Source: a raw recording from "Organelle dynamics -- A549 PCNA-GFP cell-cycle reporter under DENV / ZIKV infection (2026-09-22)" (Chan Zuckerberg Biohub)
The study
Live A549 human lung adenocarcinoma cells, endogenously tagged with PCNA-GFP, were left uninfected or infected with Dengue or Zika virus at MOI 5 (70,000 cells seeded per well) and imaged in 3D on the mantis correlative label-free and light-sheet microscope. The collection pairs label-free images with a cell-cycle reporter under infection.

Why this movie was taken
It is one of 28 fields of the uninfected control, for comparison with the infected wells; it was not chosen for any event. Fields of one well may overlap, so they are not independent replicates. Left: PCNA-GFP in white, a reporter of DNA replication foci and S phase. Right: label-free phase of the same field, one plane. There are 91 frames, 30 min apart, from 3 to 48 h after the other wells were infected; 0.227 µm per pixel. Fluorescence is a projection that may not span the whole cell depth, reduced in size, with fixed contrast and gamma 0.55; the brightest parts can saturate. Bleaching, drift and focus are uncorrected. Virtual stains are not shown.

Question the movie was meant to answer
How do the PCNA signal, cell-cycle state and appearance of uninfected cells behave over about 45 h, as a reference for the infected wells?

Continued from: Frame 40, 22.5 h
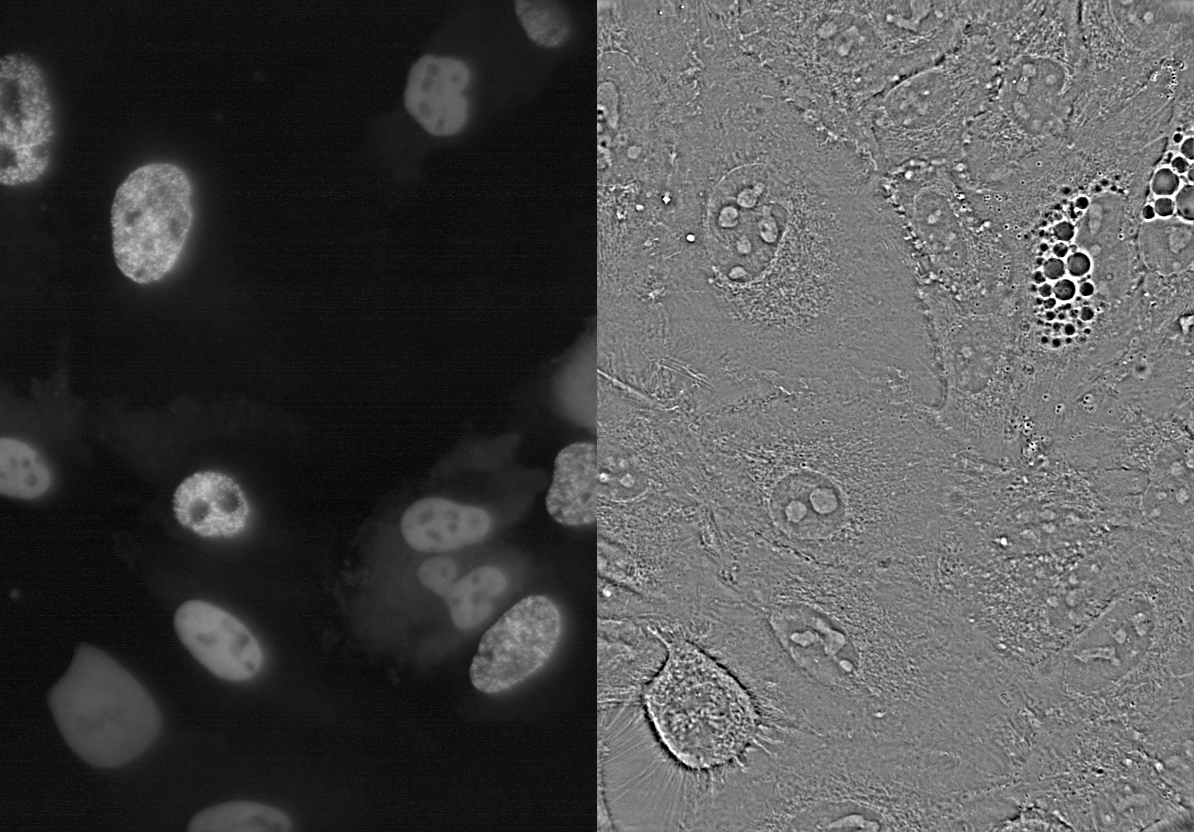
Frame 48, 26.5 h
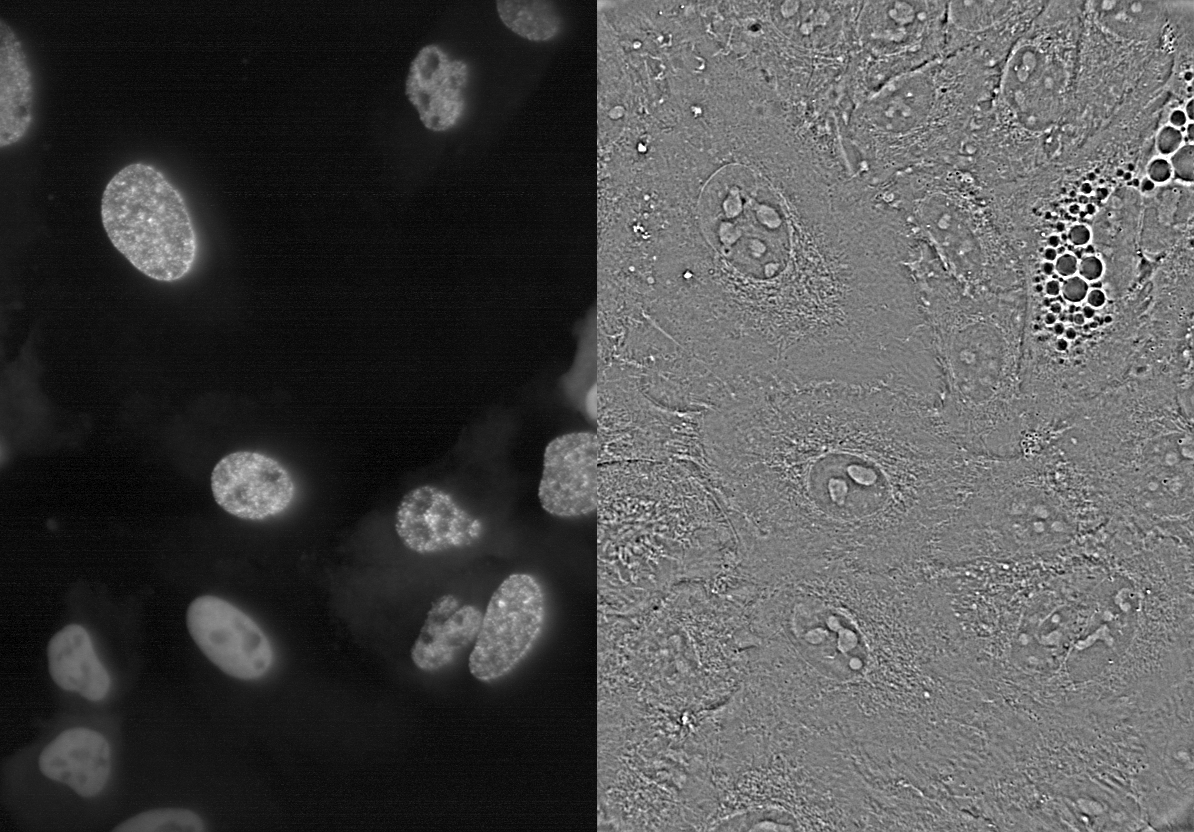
The former neighbour's two daughters enter S phase at different times, so sisters need not keep step as the marginal cell's pair did. The lobed daughter is smooth at 23.5 h and full of foci by 24.0 h, about 8 h after division; its rounded sister stays smooth until 26.0 h and loads PCNA by 26.5 h, after more than 10 h. The constricted shape therefore neither blocked S entry nor put the lobed cell behind its sister. Foci are present in all its visible lobes, consistent with a shared signal, probably cyclin-CDK activity, and its lobes later draw closer together.

The lower-corner cell divides by 23.0 h, and by 23.5 h both daughters have re-formed nuclei that hold smooth PCNA, as in G1. An indented nucleus near the upper margin also begins replicating between 23.0 and 23.5 h.

The marginal cell's daughters have now replicated for about 11.5-13 h and the upper oval for 11 h; brighter, coarser foci in one daughter suggest later S.

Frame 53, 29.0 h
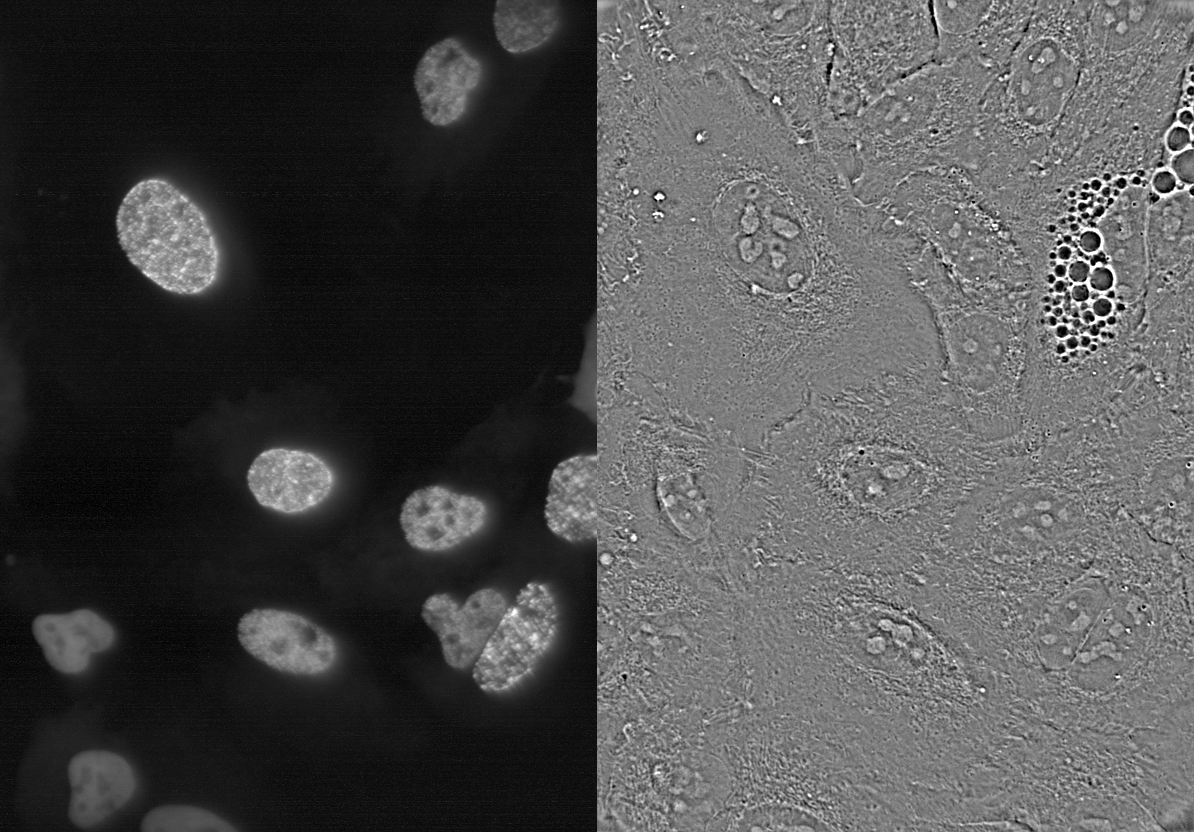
Another cell crosses from G1 into S phase. The oval nucleus between the lower-corner daughters and the former neighbour's daughters is smooth at 26.5 h and full of PCNA foci by 27.0 h. It is the lowest cell's daughter that stayed in view, so its G1 lasted about 15.5 h, at least twice that of the marginal cell's daughters. Its sister, still at the lower margin, keeps smooth PCNA.

The marginal cell's daughters have now replicated for about 14-15.5 h. The elongated one gathers PCNA into coarser, brighter foci, strongest at 29.0 h, and its sister coarsens too, so both are probably moving toward late S roughly in step. The central nucleus instead shows finer foci and a clearer PCNA rim, probably a mid-S peripheral pattern. The upper oval is still replicating after about 13.5 h.

The lower-corner daughters stay smooth, in G1, about 6 h after division. A cell at the opposite margin without clear PCNA-GFP probably divides: its nucleoli vanish and condensed chromosomes appear at 26.5 h, it contracts into a star shape around them at 27.0 h, and by 28.0 h it has respread with a smaller nucleus carrying nucleoli. Its second daughter is not resolved.

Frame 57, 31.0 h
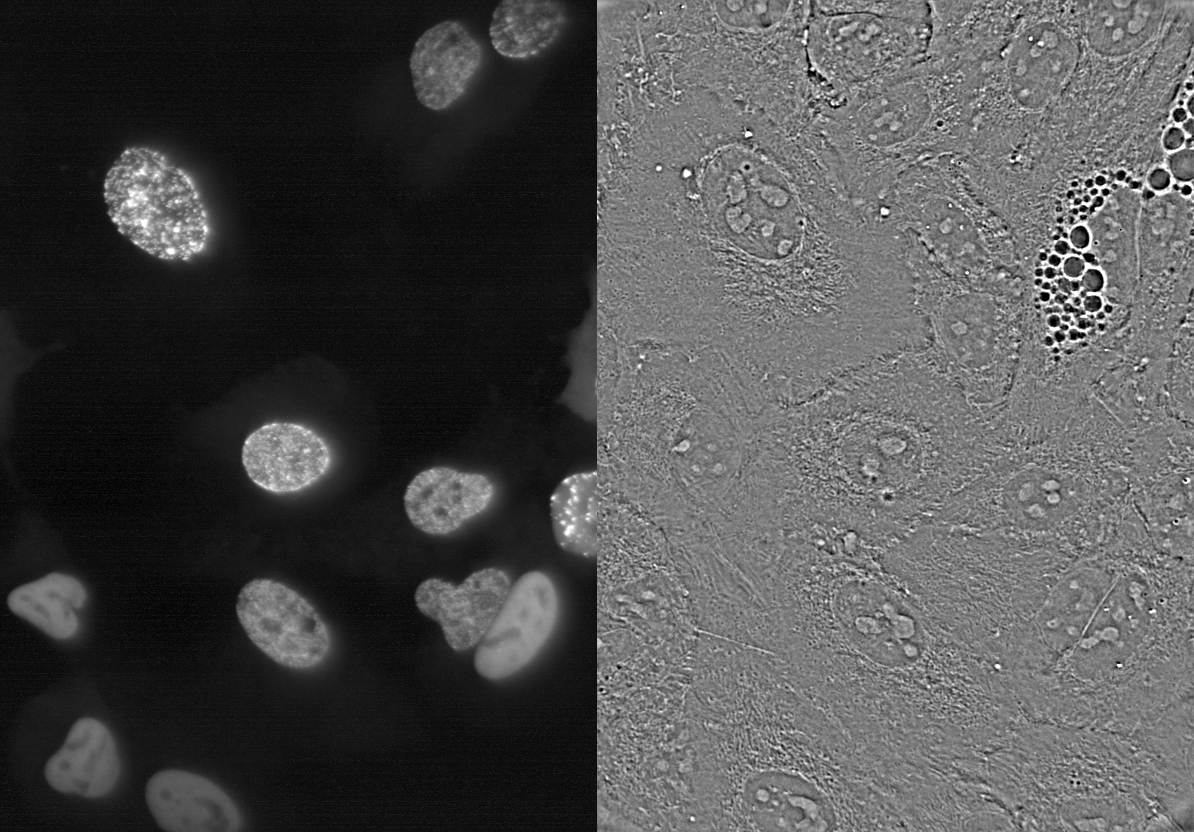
One of the marginal cell's daughters completes replication and enters G2 after about 17 h in S phase. In the elongated nucleus, PCNA gathers into large, separate foci over an increasingly depleted nucleoplasm by 30.0 h; at 30.5 h only a few small foci remain over a smooth pool, and these are gone by 31.0 h. As replication ends, the clamps are probably unloaded and return to the free pool. Its sister keeps a few bright clusters at 31.0 h, only about 30 min behind, although it had entered S about 1.5 h later.

The upper oval nucleus changes from dense, fine foci to coarse, bright ones, clearest at 31.0 h, suggesting late S after about 15.5 h; the upper-margin nucleus also coarsens. The central nucleus keeps its fine foci and PCNA rim, and the lower-corner daughters remain smooth, compatible with G1 about 8 h after division.

At the upper margin, a cell without clear PCNA-GFP rounds at 29.5 h, blebs at 30.0 h and respreads with visible nucleoli by 31.0 h. Mitotic exit is possible, but two daughters are not resolved.

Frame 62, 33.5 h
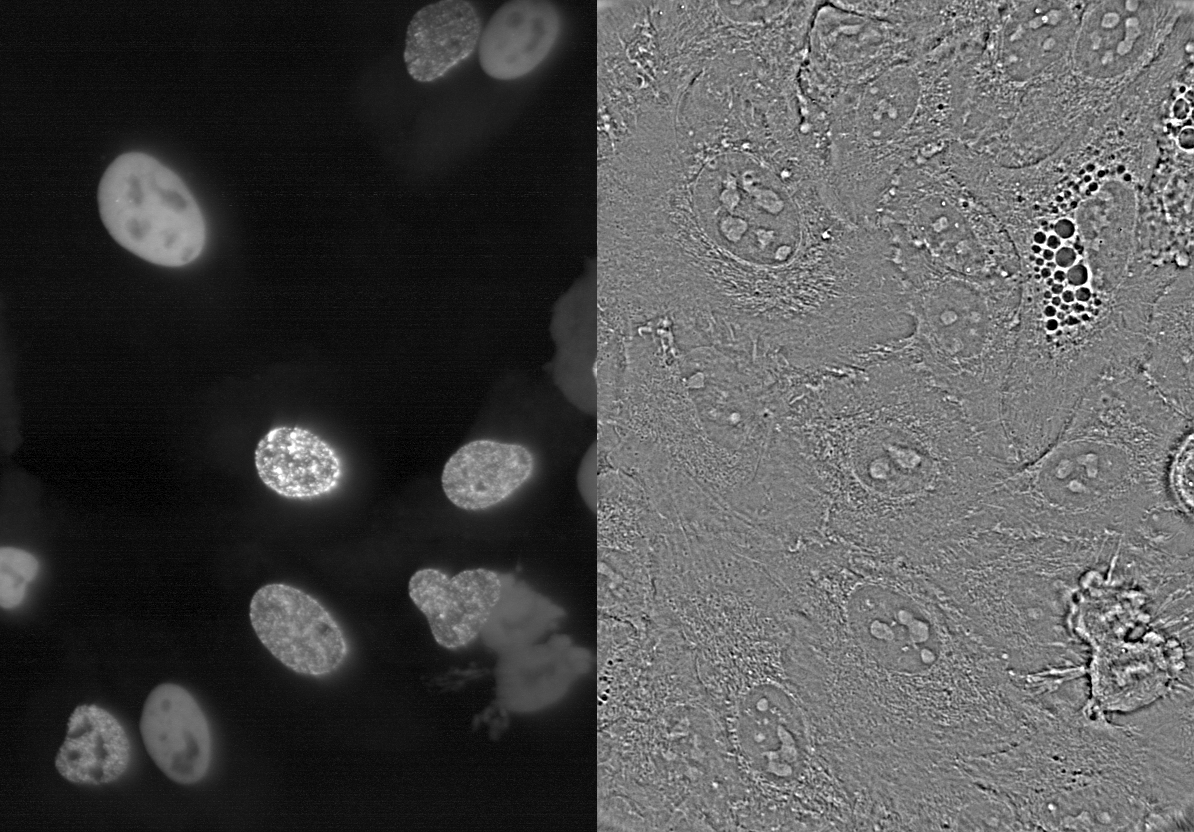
The marginal cell's two daughters reach their next division nearly together. The elongated one breaks down its envelope between 32.5 and 33.0 h, when PCNA spreads evenly through a rounded cell. By 33.5 h that cell is constricted into two blebbing lobes with trailing retraction fibres, probably cytokinesis, after a G2 of about 2-2.5 h. Its sister loses its late foci by 31.5 h, about 30 min behind; at 33.5 h its PCNA dims and a rounded cell edge appears in phase, so it is probably in mitosis too. Their roughly synchronous S entry persisted through G2.

The upper oval nucleus also completes S, after about 17 h: coarse foci on a depleted nucleoplasm at 32.0 h, a few remnants at 32.5 h, smooth PCNA by 33.5 h. The upper-margin nucleus turns smooth by 33.0 h, likewise after about 17 h.

One lower-corner daughter enters S by 31.5 h, some 8.5 h after division, while its sister drifts toward the field margin, still smooth. The smooth oval now beside the replicating daughter is the lowest cell's second daughter, in G1 for 22 h. The central nucleus's foci brighten and coarsen, probably approaching late S after about 14 h.

The droplet-filled cell at the margin rounds up by 32.5 h and blebs at 33.5 h, as in a division, though its daughters are not resolved.

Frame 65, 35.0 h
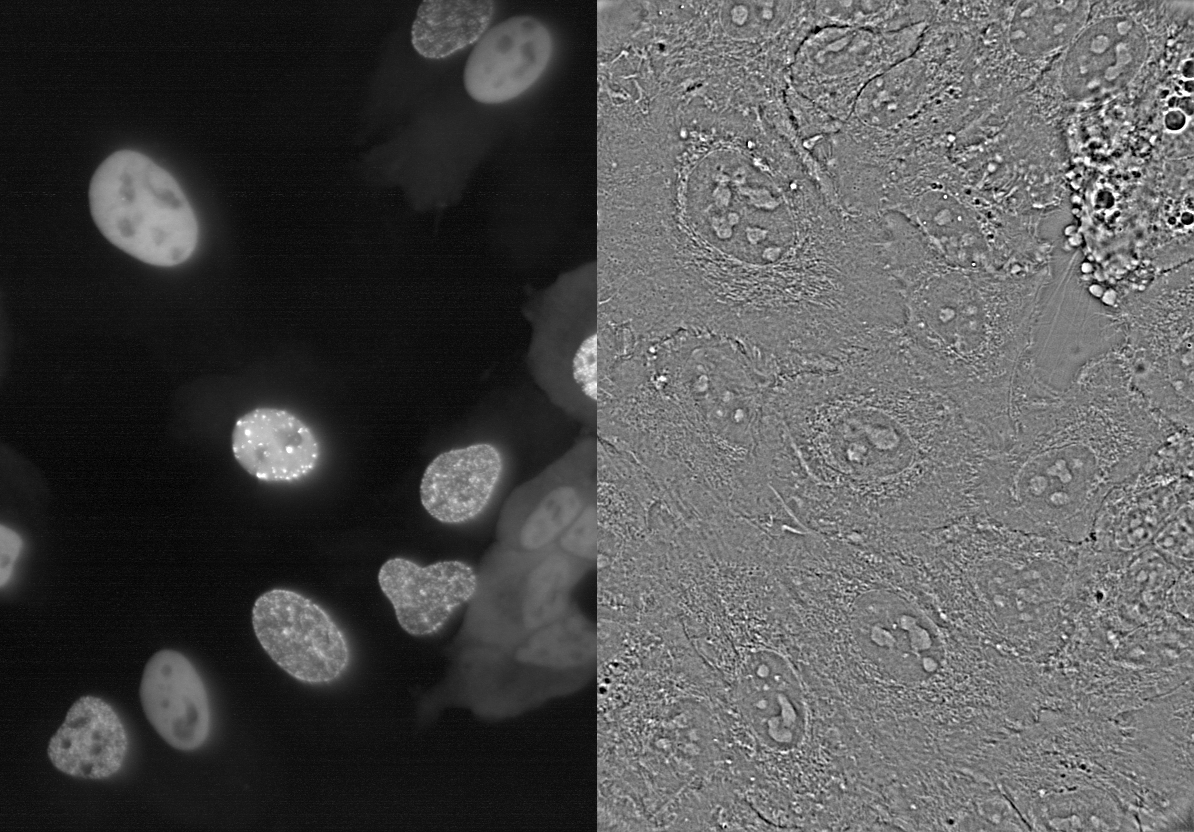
The marginal cell's two daughters complete division close together, confirming that the dimming sister was in mitosis. Both families respread by 34.0 h, and by 35.0 h four small nuclei lie in cytoplasm still full of PCNA, with nuclear PCNA rising as re-import proceeds in early G1.

The central nucleus nears the end of an S phase of about 15-16 h. PCNA collects into coarse foci over a depleted nucleoplasm at 34.5 h; by 35.0 h most has returned to a smooth pool, leaving bright, mainly peripheral foci, probably the last heterochromatin replicating.

The second droplet-filled cell abruptly rounds up at 34.5 h, leaving retraction fibres, then elongates and blebs by 35.0 h. That pace suits mitosis, so its droplet load may not prevent division, but separate daughters are not yet resolved and death remains possible.

The upper oval and upper-margin nuclei remain intact in G2. The former neighbour's daughters keep replicating, and the lowest cell's second daughter is still smooth, 23.5 h after division.

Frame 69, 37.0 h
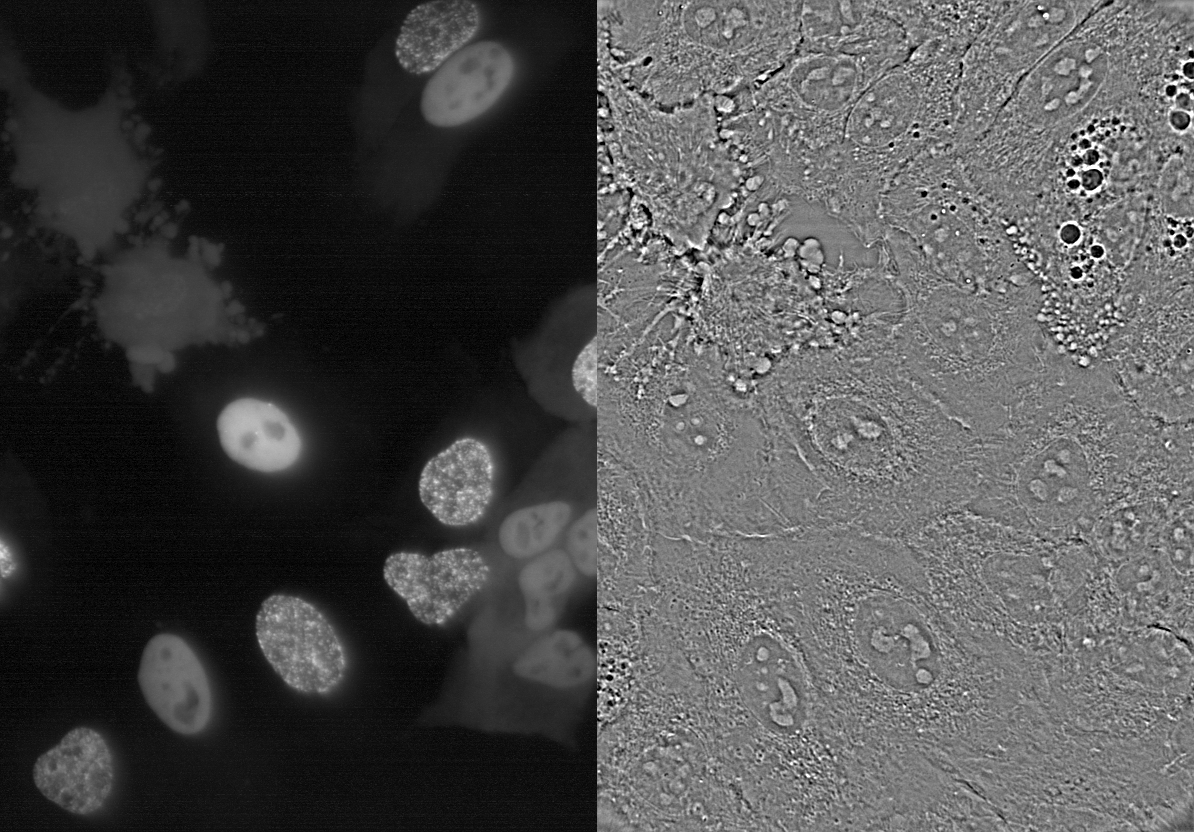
The upper oval cell runs through mitosis in under 2 h, about 3 h after its last replication foci faded. Its envelope is intact at 35.5 h, and by 36.0 h diluted PCNA fills the contracting, still elongated cell. At 36.5 h a dark bar, the metaphase plate, crosses its long axis, so the two heavily blebbing daughters at 37.0 h separate along that axis. In other cells, shape and retraction fibres like those seen here help orient the spindle.

The central nucleus finishes bulk replication by 35.5 h, but a few tiny PCNA foci at the rim and near nucleoli dwindle until 37.0 h, another lingering finish.

The droplet-filled cell divides: between 35.5 and 37.0 h its single droplet cluster has become two, each beside its own nucleus, while the blebs shrink and the cell bodies flatten. Mitosis therefore shares its droplets between daughters. The marginal family's four nuclei sharpen as cytoplasmic PCNA fades, consistent with continued re-import in G1. The former neighbour's daughters develop brighter, coarser foci, probably approaching later S.

The lowest cell's second daughter remains smooth 25.5 h after division. The lower-corner sister that drifted to the margin is smooth at 36.0 h, and a nucleus there carries foci by 36.5 h, so it probably enters S about 13.5 h after division.

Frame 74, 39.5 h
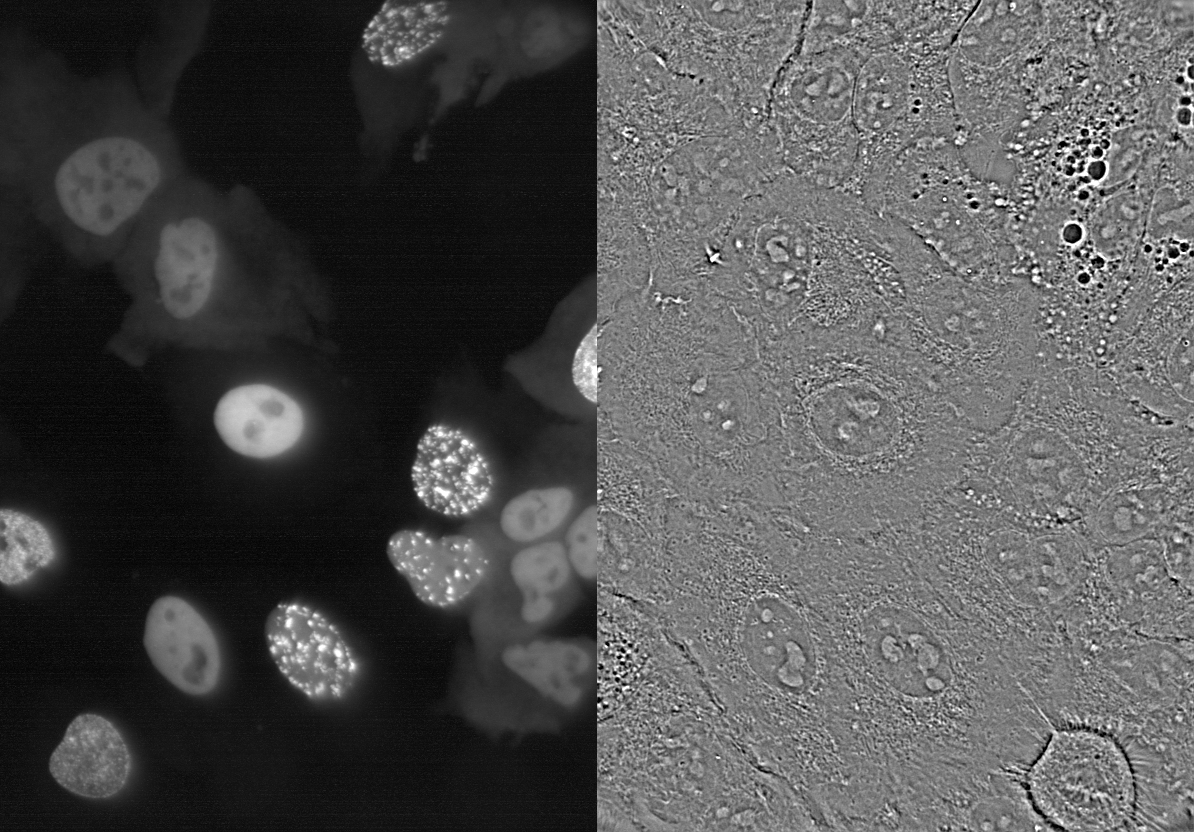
The former neighbour's lobed daughter reaches the end of S phase ahead of its rounded sister, in the order they began. In the lobed nucleus, foci coarsen by 39.0 h, and at 39.5 h only scattered ones remain over a recovering smooth PCNA pool, after about 15.5 h of replication. The sister, which started 2.5 h later, still holds large foci over a depleted nucleoplasm, as do the oval nucleus nearby and the indented upper-margin one, all probably in late S.

The smooth upper-margin cell breaks down its envelope between 37.5 and 38.0 h, after a G2 of about 5 h. It blebs at 38.5 h and respreads with a faint nucleus by 39.5 h, probably in early G1, though only one daughter nucleus is clear.

The upper oval's daughters re-form nuclei by 37.5 h, within 30 min of blebbing, then enlarge. The central nucleus is now smooth, in G2. The lowest cell's second daughter still has no foci 28 h after division, far longer than its sister's 15.5 h G1. A cell without clear PCNA-GFP rounds up on retraction fibres, probably entering mitosis.

